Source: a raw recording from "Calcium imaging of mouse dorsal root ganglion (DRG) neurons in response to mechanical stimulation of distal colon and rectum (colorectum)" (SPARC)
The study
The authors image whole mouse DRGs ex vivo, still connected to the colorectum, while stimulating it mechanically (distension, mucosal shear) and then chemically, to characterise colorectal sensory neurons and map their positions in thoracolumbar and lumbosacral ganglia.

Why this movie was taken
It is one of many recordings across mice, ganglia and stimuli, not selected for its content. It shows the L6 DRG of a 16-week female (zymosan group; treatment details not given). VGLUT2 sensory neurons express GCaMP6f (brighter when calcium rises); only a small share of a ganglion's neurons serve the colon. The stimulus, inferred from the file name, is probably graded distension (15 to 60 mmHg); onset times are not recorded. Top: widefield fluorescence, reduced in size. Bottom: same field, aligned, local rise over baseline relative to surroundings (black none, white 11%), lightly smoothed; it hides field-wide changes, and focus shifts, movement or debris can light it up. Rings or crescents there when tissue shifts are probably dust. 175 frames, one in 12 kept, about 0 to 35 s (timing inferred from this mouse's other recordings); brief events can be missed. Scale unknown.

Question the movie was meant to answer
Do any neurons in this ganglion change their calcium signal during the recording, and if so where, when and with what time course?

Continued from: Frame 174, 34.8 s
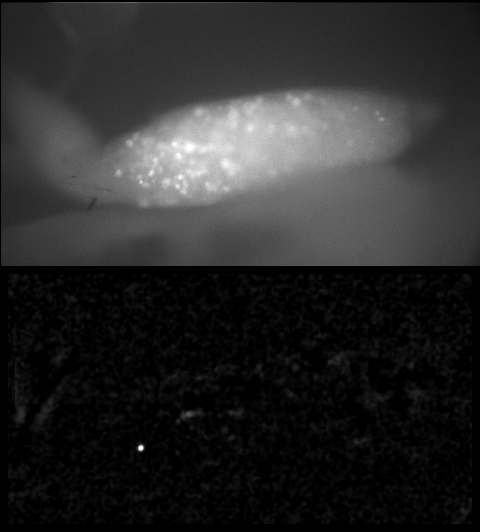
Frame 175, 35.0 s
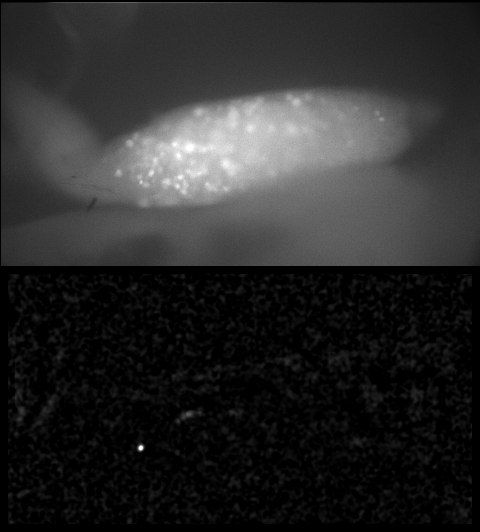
The ganglion does not visibly change its activity in this last step: the neuron near the thick nerve remains loaded with calcium, and no other cell switches on. Its soma stays compact and in place while the nerve-edge streaks weaken, so its signal does not follow the tissue's movement. In fluorescence it continues the slow fall already under way, to about 17% above its quiet level, so it ends the recording still well short of recovery. A fifth of a second is too short to separate slowing spikes from slow clearance.

The mid-ganglion smear tilts slightly as the nerve edge settles, which fits residual displacement.

The far-end and upper-margin neurons remain silent, so whatever drove their repeated discharges has not returned. Their shared rises and falls make them the better candidates for colorectal mechanosensors, but confirming that would need the stimulus record.

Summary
In this L6 ganglion, stretch of a peripheral target probably makes sensory endings fire. Spikes that invade the soma open calcium channels, and GCaMP6f reports the calcium load. Most neurons stayed at resting fluorescence. A few, mainly in the half away from the thick nerve, loaded and unloaded calcium in four episodes, each beginning as the tissue was pulled (about 5.4, 11.9, 18.3 and 24.7 s). All four ended with a shared fall just after the tissue sprang back (about 10, 16.7, 23.1 and 29.8 s), as expected if a shared drive stopped and pumps then cleared the calcium. The outermost neuron joined every time. Its inner partner joined strongly in the first two and briefly in the third. Of two upper-margin neurons, the smaller joined late in the first two; the larger was almost silent in the first and joined the last three. A small cell beside the outermost appeared only in the last two.

The tissue was held displaced for nearly 5 s at a time, about 6.4 s apart, in steps of roughly 1 : 2.5 : 4.5 : 7. This fits graded distension: earlier work with this preparation used 5-s steps of 15, 30, 45 and 60 mmHg (PMC6513768). A distension recording of the same ganglion shows a similar staircase. A separate neuron near the thick nerve was loaded at the start, faded over about 8 s, reloaded from about 27.5 s, peaked near 32 s and was falling at the end.

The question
Yes, a few neurons change their calcium. The movie answers where and when clearly, but cause only partly. The outermost soma at 6.8, 12.5, 19.3 and 25.1 s gives the best evidence: it rises within a second or so by about 15 to 23%, stays raised for several seconds and falls within one or two after the tissue returns, while its resting-bright neighbours do not follow. The upper-margin pair is clearest at 16.7 s, and the nerve-end neuron at 0.0 and 35.0 s. Weaker somata, including one mid-ganglion, responded in the first episode; a deep, blurred responder is probable. The map's ceiling hides peaks, though the fluorescence itself is not saturated for these cells. Defocus grows with each pull, so later responses are underestimated. Without stimulus times the responders remain candidate colorectal afferents, but the outermost, inner and upper-margin positions also light up in the same ganglion's mucosal shear recording, which makes a colorectal origin more likely.

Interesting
1. The nerve-end neuron has its own schedule. It is raised at the same place at 0.0 and 35.0 s, kept rising for two seconds while the others unloaded, and showed no clear response at the matching position in the shear or second distension recording. It may fire spontaneously or serve another target; independence is likely, the reason unknown. Test: long unstimulated recordings, then blocking the peripheral nerve, with colorectal retrograde tracing.

2. Recruitment follows the size of the pull. The larger upper-margin soma and the small cell beside the outermost are missing at the smallest step and present at larger ones, and the second distension recording shows the same at matching positions, which suggests higher thresholds. Afferents answering only 30 mmHg or more are classed as high-threshold (PMC6513768). The inner cell weakens over successive steps in both recordings, so fatigue or adaptation is likely, with defocus adding to it. Confidence is moderate. Test: randomised, repeated pressures with focus tracking.

3. The strongest repeating responders lie in the half away from the thick nerve. High-threshold muscular afferents cluster caudally in L6 while other classes spread out (PMC6513768), but this ganglion's orientation is unknown, weaker responders lie elsewhere and focus is uneven, so confidence is low. Test: map traced, distension-responsive somata in depth across many L6 ganglia.

